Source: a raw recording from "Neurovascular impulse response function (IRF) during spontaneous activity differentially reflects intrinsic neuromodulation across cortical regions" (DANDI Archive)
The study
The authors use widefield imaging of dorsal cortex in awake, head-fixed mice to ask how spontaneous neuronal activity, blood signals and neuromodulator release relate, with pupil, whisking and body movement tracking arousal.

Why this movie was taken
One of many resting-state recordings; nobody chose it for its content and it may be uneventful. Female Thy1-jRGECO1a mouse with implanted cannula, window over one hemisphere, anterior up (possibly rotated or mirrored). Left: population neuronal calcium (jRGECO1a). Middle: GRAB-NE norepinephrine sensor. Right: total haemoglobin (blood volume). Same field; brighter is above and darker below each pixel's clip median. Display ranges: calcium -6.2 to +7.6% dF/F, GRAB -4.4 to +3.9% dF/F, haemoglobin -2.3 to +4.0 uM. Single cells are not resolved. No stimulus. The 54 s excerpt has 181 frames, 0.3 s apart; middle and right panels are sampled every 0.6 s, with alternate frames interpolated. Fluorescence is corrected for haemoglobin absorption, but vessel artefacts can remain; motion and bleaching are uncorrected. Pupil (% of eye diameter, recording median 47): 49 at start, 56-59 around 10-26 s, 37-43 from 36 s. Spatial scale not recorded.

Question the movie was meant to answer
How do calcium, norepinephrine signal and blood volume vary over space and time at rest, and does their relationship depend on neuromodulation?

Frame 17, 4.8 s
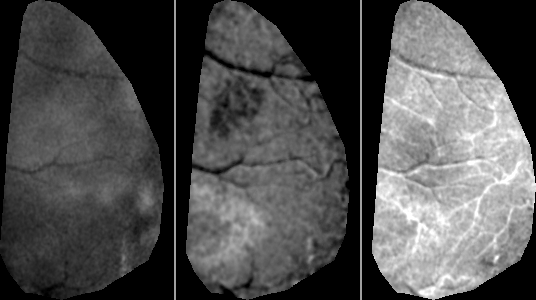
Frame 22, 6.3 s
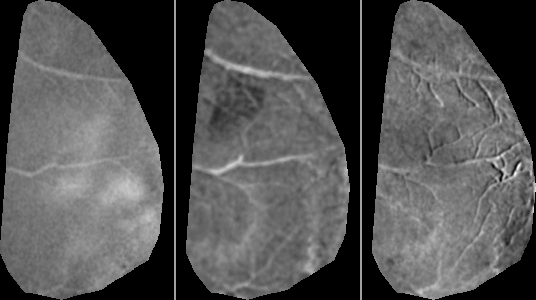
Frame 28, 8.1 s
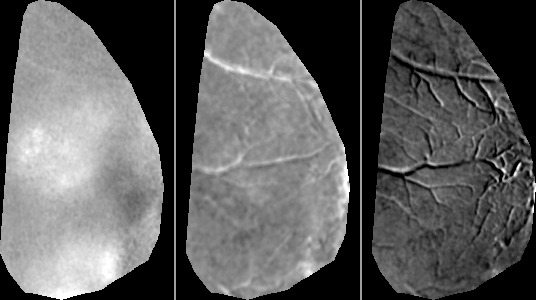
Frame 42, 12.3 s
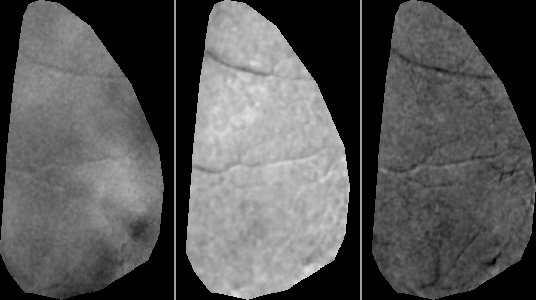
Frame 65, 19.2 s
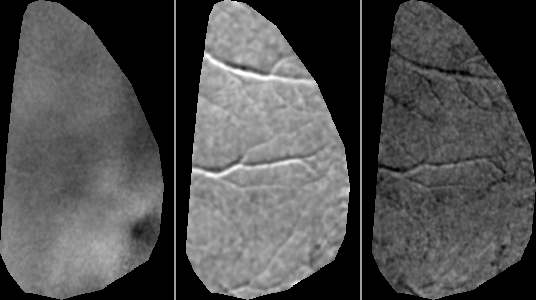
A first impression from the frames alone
Shared neuronal quiet periods come about 0.6-0.9 s before blood surges, including an untested one at the last frame. Seen: hemisphere-wide calcium lows at 4.2, 37.8, 39.6 and 48.6 s are followed by strong filling at 4.8, 38.4, 40.5 and 49.2 s. Local coupling to activity predicts the opposite sign unless the surge answers the activity before the quiet period. The clip ends in another deep calcium low at 54.0 s with blood still falling, so a surge near 54.6-54.9 s is a clean prediction. Inference: a shared low-arousal event could first withdraw cortical drive and then release vascular tone, or both could be phases of one pulse. Residual blood absorption may deepen the lows, but blood is still falling at 54.0 s.

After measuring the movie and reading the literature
Quiet moments precede blood surges in one recording
In one 54-second recording of one mouse, five of the six deepest dips in window-wide neuronal activity were followed within about 1.5 seconds by a clear window-wide rise in blood volume, but none of four other recordings repeats this convincingly and the cause was not tested.

Tests first: the decisive ones could not be run. The clip ends at 54.0 s, so the predicted surge is unseen; the rest of the run, breathing, blood pressure and NE blockade were unavailable. Repetition was tested and came out against the finding: 0 of 4 other calcium movies repeat it convincingly, and the same mouse's other session gives 0 of 6.

What is seen in this clip is nevertheless more than noise. Five of the six deepest window-wide calcium troughs are followed within 1.5 s by at least 1 uM more haemoglobin, against 21% of all clip times. The excess holds for every number of troughs tried (p 0.006-0.011) and against low-arousal times (p=0.026). The lag is 0.3-1.2 s, coarser than claimed; the 3.0 s trough has no rise of its own and blood was already rising at 48.6 s. The broad raw correlation (-0.63) mostly reflects slow state; high-passed it is -0.43, p=0.05, and it occurs in both pupil halves, against a low-arousal-only account.

Processing could contribute: frames were thinned and interpolated, the extremes clip, and each pixel is referred to its clip median. The result uses real blood samples, survives in non-vessel unsaturated pixels, and zero-lag correlation is near zero, so simple absorption is unlikely; aliasing of breathing and motion in calcium are not excluded.

Is it delayed filling after earlier activity? In this clip the prior peak does not predict blood positively, though it does in other6. Is it the low itself? Surges fill all 49 blocks without consistently tracking local trough depth, and regional differences show the ordinary sign: +0.38 at 1.2 s across distant pairs. Before subtraction, 48 of 49 blocks are negative, so the inverted part is the shared component.

Norepinephrine is a plausible partner. GRAB-NE falls as blood rises in 5 of 5 active-sensor movies and not significantly in the one mutant movie. But it does not lead, and whether it absorbs the calcium effect depends on assumed contamination: p=0.106 with none, p=0.028 at three times the mutant's slope. A shared arousal episode is therefore my preferred account at about 45%, by inference only.

The dataset abstract already gives NE vasoconstriction and calcium-plus-NE prediction; the paper was not found. The nearest paper opened is PMC5786066, linking arousal drops to later global haemodynamic peaks. What is left is a mouse calcium example in one clip, with opposite shared and regional signs, awaiting repetition.

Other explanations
1. Few events plus slow low-arousal drift and blood oscillation: about 25%. For: one clip of one mouse, 0 of 4 repeats, 0 of 6 in the same mouse's other session, high-passed p=0.05. Against: 5 of 6 events, p 0.006-0.011 for every trough count tried, p=0.026 within low-arousal times.
2. Systemic event (blood pressure, breathing, sympathetic) driving both: about 8%. No such record; untested.
3. Delayed ordinary hyperaemia to the preceding calcium peak: about 8%. For: relative local coupling is ordinary; a small peak at 3.6-3.9 s precedes the 5.4 s surge; prior peak is positive in other6 (+0.31, p<0.01). Against in the main movie: prior peak weight -0.19 (p=0.82 for a positive effect), recent calcium -0.40 (p=0.007). Regression, not the reader's full-run matching, which cannot be run.
4. The calcium low itself dilates vessels: about 7%. For: it leads, and calcium retains weight under some contamination assumptions. Against: no spatial match, opposite sign for regional differences, 0 of 4 repeats, blood already rising at the 48.6 s trough.
5. Residual absorption, motion, clipping or aliasing: about 7%. Against: calcium-HbT r near 0 at lag 0, non-vessel unsaturated pixels agree. Calcium was thinned to 0.3 s and HbT to 0.6 s, so breathing can alias.

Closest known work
Nearest: PMC5786066 (opened in passages; Liu 2018). Same: momentary arousal drops precede global haemodynamic peaks. Differs: macaque/human fMRI and LFP, with a gamma burst in the sequence. Left as new: an excitatory calcium low about 1 s before window-wide filling in mouse, counted in one clip only.
PMC7758068 (opened in passages): mouse HbT lags MUA by about 1.2 s, positive (r 0.24 awake, 0.44 NREM), weak to negative for LFP below 30 Hz awake.
PMC10592480 (opened in passages): same indicator, positive coupling using 1.5 s lag; mentions global brain and pressure modulations as possible extra influences.
PMC6861267 (opened in passages): sleep K-complexes with vasoconstriction-like global signal; opposite direction.
PMC9235295 (opened in passages): blood flow predicted by a positive kernel on firing.
PMC12604857 (opened in passages): nNOS neurons affect delta power and vasomotion; not tested here.
PMC11177117 (opened in passages): a two-fluorescence, two-reflectance imaging system and its correction.

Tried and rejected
Spatial match of trough depth to surge: inconsistent. Prior peak as predictor: no in the main movie, yes in other6. Past NE as leader: R2 0.03 high-passed. Low-arousal specificity: rejected, both pupil halves negative. NE fully accounting for the calcium low: not established, depends on assumed contamination. Cross-validated kernels, high-passed: recent calcium R2 0.16, earlier 0.04, NE 0.22, both 0.23. In other5 NE makes calcium non-significant high-passed (p=0.106) but not raw (p<0.01). Local coupling as a by-product of removing the window mean: rejected by pair differences, +0.38. Thinning: 0.9 s smoothed calcium gives -0.42, so sampling phase is not critical, but the original 10 Hz data are needed to exclude aliasing. Surge at 54.6-54.9 s: no frames.

